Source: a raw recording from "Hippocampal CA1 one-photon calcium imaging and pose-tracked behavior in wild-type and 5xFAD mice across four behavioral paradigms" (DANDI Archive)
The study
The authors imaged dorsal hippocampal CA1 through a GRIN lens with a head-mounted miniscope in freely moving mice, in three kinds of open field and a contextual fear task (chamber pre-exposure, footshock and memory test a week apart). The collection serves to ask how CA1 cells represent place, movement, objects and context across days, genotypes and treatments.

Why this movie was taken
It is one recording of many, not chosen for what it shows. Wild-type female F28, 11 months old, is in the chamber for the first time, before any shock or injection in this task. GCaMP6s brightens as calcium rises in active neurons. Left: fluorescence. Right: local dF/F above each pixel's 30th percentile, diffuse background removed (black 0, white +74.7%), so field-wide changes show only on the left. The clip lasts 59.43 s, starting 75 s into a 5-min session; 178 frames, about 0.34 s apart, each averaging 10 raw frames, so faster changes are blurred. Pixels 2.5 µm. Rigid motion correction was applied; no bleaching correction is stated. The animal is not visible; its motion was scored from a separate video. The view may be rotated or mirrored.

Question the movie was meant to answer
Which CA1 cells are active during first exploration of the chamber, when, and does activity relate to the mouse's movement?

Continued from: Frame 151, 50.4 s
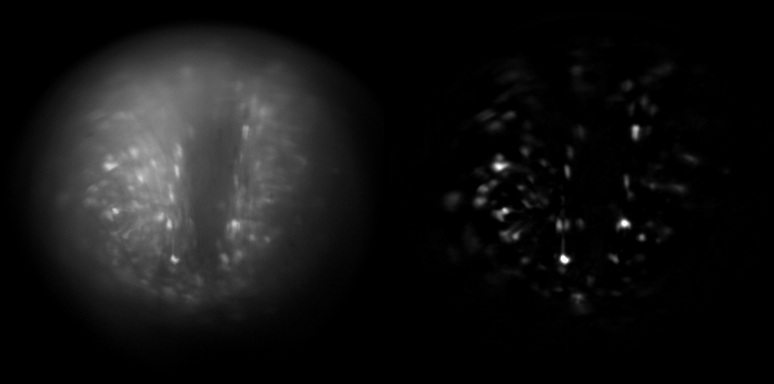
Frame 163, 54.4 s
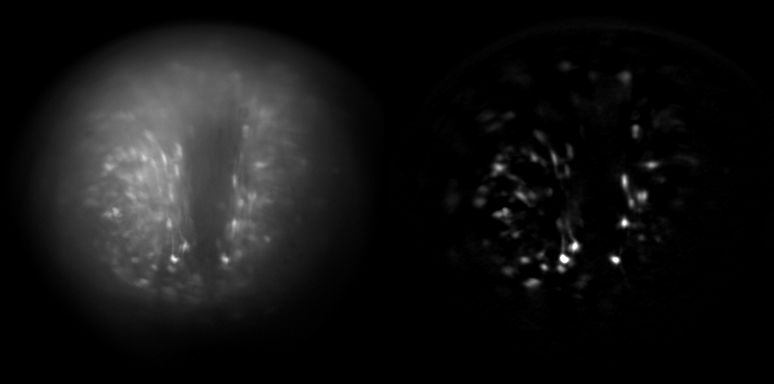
CA1 stays in its lull for about two seconds while the low soma fires a fresh burst, then recruits a group on both flanks from about 53 s. Between 50.4 and 51.4 s the low soma's fluorescence climbs by roughly 40%, although it already sat at the display ceiling, and the contrast of its straight process more than doubles, so spikes probably reload its dendrite. One small cell lower in the cluster lights up in the same second.

By 53.7 s, the compact cell low across the band that led near 41 s fires again after more than ten seconds of fading, with a thin process trailing from it. The elongated band-edge focus brightens along its lower extension together with a neighbouring cell. The upper band-edge neuron stays dim as this line relights, so the line probably belongs to the elongated cell or an adjoining one.

By 54.4 s, a cell beside the low soma rises steeply with its own process running upward, and an elongated neuron lights up in the upper cluster. Onsets spread over more than a second favour staggered recruitment over one synchronous burst, though slight tissue movement could sharpen the processes. Her body motion is 435 at 52–54 s and drops to 155 at 54–56 s, so the group starts as she slows rather than as she speeds up.

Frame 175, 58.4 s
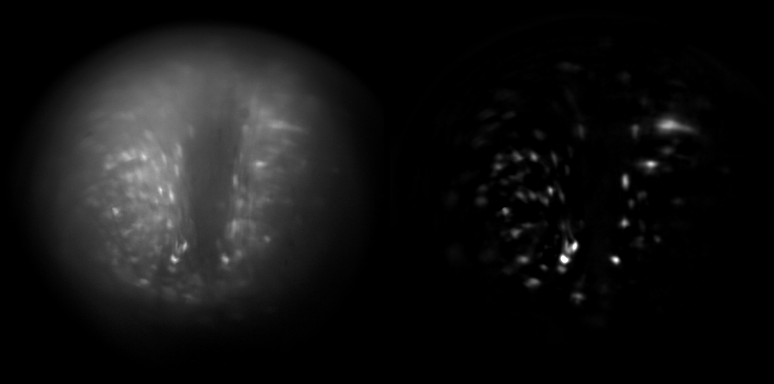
CA1 ends its 53 s recruitment with a dendritic calcium surge beside the low soma, then declines until a separate group starts on the opposite flank. By 55.1 s the processes of the low soma and its neighbour open into a soft plume, probably out-of-focus branches loaded by strong spiking. A third focus appears between the two somata by 55.7 s and persists, either another cell or a swelling proximal dendrite. By 57.1 s the plume is less than half as strong, while the low soma has lost only about a tenth of its fluorescence, again suggesting faster dendritic clearance.

Across the band, the elongated cell peaks around 55–56 s and then slowly loses calcium. Farther out, a cell that had been fading rebrightens by 57.8 s, probably by firing again, as a broad streak emerges above it and strengthens by 58.4 s. A focus at the band's foot also appears. Most of the strong cluster keeps dimming, so the new drive is selective. The streak's blur suggests out-of-focus cells or processes. The mouse moves little throughout (index 155 at 54–56 s, 245 at 56–58 s), so vigorous movement triggers neither the surge nor the new group.

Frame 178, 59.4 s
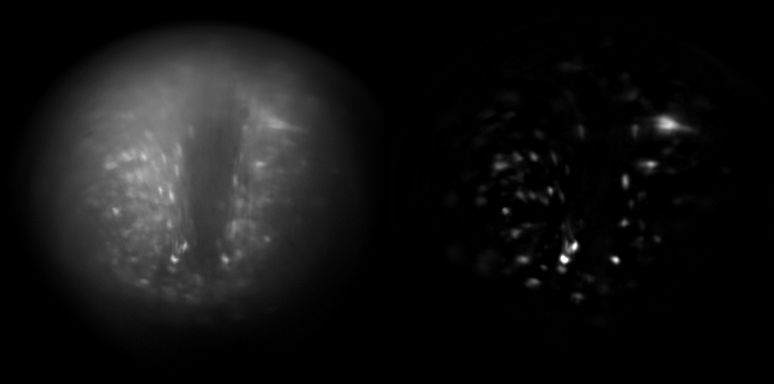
CA1 ends the clip in decline, with the new drive on the opposite flank staying local instead of spreading into a wider wave. The broad streak toward that flank's far end swells until about 59.1 s and then holds, while the cell beneath it, which had just rebrightened, is already losing calcium. Their opposite courses suggest separate sources: a short burst in the cell, and longer activity in the streak's out-of-focus cells or processes. The elongated band-edge cell and the focus at the band's foot also dim. The low soma and its neighbour still look bright, but the low soma's fluorescence and its process are slowly falling, so its firing has probably tapered.

Over the minute, changing subsets took turns on both flanks, several cells fired again after long gaps, and many onsets clustered into waves. The waves do not track vigorous movement. Her body motion was low during the largest activity (index 95–152 at 16–20 s, 178 at 46–48 s) and highest (858 at 36–38 s) when the population was nearly silent. Across 2 s bins the area occupied by active foci falls as motion rises (rank correlation −0.68). That would suit firing tied to pauses, such as scanning or staying at one place, but her position, and hence place tuning, is not recorded here.

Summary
CA1 pyramidal cells combine entorhinal and CA3 input under local inhibition, so usually only a subset fires at once. GCaMP6s reports their calcium, which outlasts the spikes. In this minute of first exploration, changing subsets took turns on both flanks of a mostly dark band. Many cells were already active at 0 s. A group joined near 6 s, recruitment resumed at 12.8 s, and a near-synchronous wave followed at 15.1–15.8 s. Another began at 18.5 s and jumped at 19.1–19.5 s to the clip's highest activity, with the diffuse glow up almost 7% in one frame. At about 25 s several earlier leaders refired with new cells. A slower build followed by 33.2 s. One low soma then led a lull from 35.6 s, with calcium along a straight process. Further groups joined at 38.3–41.6, 45.0–46.7 (glow up about 12%) and 53–55 s. By 59.4 s most cells were declining, except a blurred streak on the opposite flank. Some leaders stayed bright for seconds, probably through continued spiking.

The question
Largely answered for this minute. The movie shows which foci were active and when: compare the scattered activity at 0.0 s, band-edge and mid-cluster cells at 15.8 s, band-edge leaders at 27.2 s, the low soma with upper band-edge and outer-cluster cells at 46.0 s, and the few leaders at 59.4 s. Foci are not confirmed single cells: some overlap, some may be dendrites, and steadily active cells would sit in their own baseline and look dark.

Activity did not rise with movement. The area of active foci fell as the scored body motion rose (rank correlation −0.68 over thirty 2 s bins, more extreme than all 29 circular shifts; −0.57 without the 16–22 s peak). Active foci covered 2.3% of the field in the five stillest bins and 0.9% in the five most vigorous. The number of new onsets per bin was not clearly related (−0.12), and neither was the diffuse glow (−0.26). This is one minute from one mouse, and the relation is not general: in three other clips, including this mouse's later memory test, the glow rose with motion (about 0.6–0.7). The motion index is neither speed nor position, so place tuning is untested. Novelty cannot be judged without a familiar-chamber comparison.

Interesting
1. Population activity was highest while she was nearly still (16–20 and 46–48 s) and lowest during her strongest movement (36–38 s), when the low soma fired almost alone. Higher firing in immobility fits voltage imaging of CA1 during novel exploration [PMC12517686]. Pauses for scanning, a place she lingered in, or network events at rest could cause it. I am fairly confident of the relation here, not of its cause. Test it over the whole session with speed, position and LFP.

2. Recruitment came in waves spanning both flanks. Up to 18 foci began to rise within about a second near 15.4 s; shifting each focus in time independently gave a median maximum of 9 and never more than 13 in 1,000 shuffles. The glow rose with the main waves, so shared input, arousal or neuropil could contribute. I am confident the clustering exceeds chance, less that each onset is one cell. Extract demixed traces and repeat the test with LFP.

3. The low soma's straight process brightened with it near 36 and 44 s and then faded sooner: from 44.0 to 49.7 s its contrast fell about two-thirds, while the soma lost about a quarter from its peak. This could mean spikes load a dendrite that clears calcium faster. A line just above it at 45.3 s probably belongs to a neighbouring cell, because it rose and fell with that cell. I am fairly confident of the timing, less of the anatomy. Two-photon imaging with sparse labelling would test this.

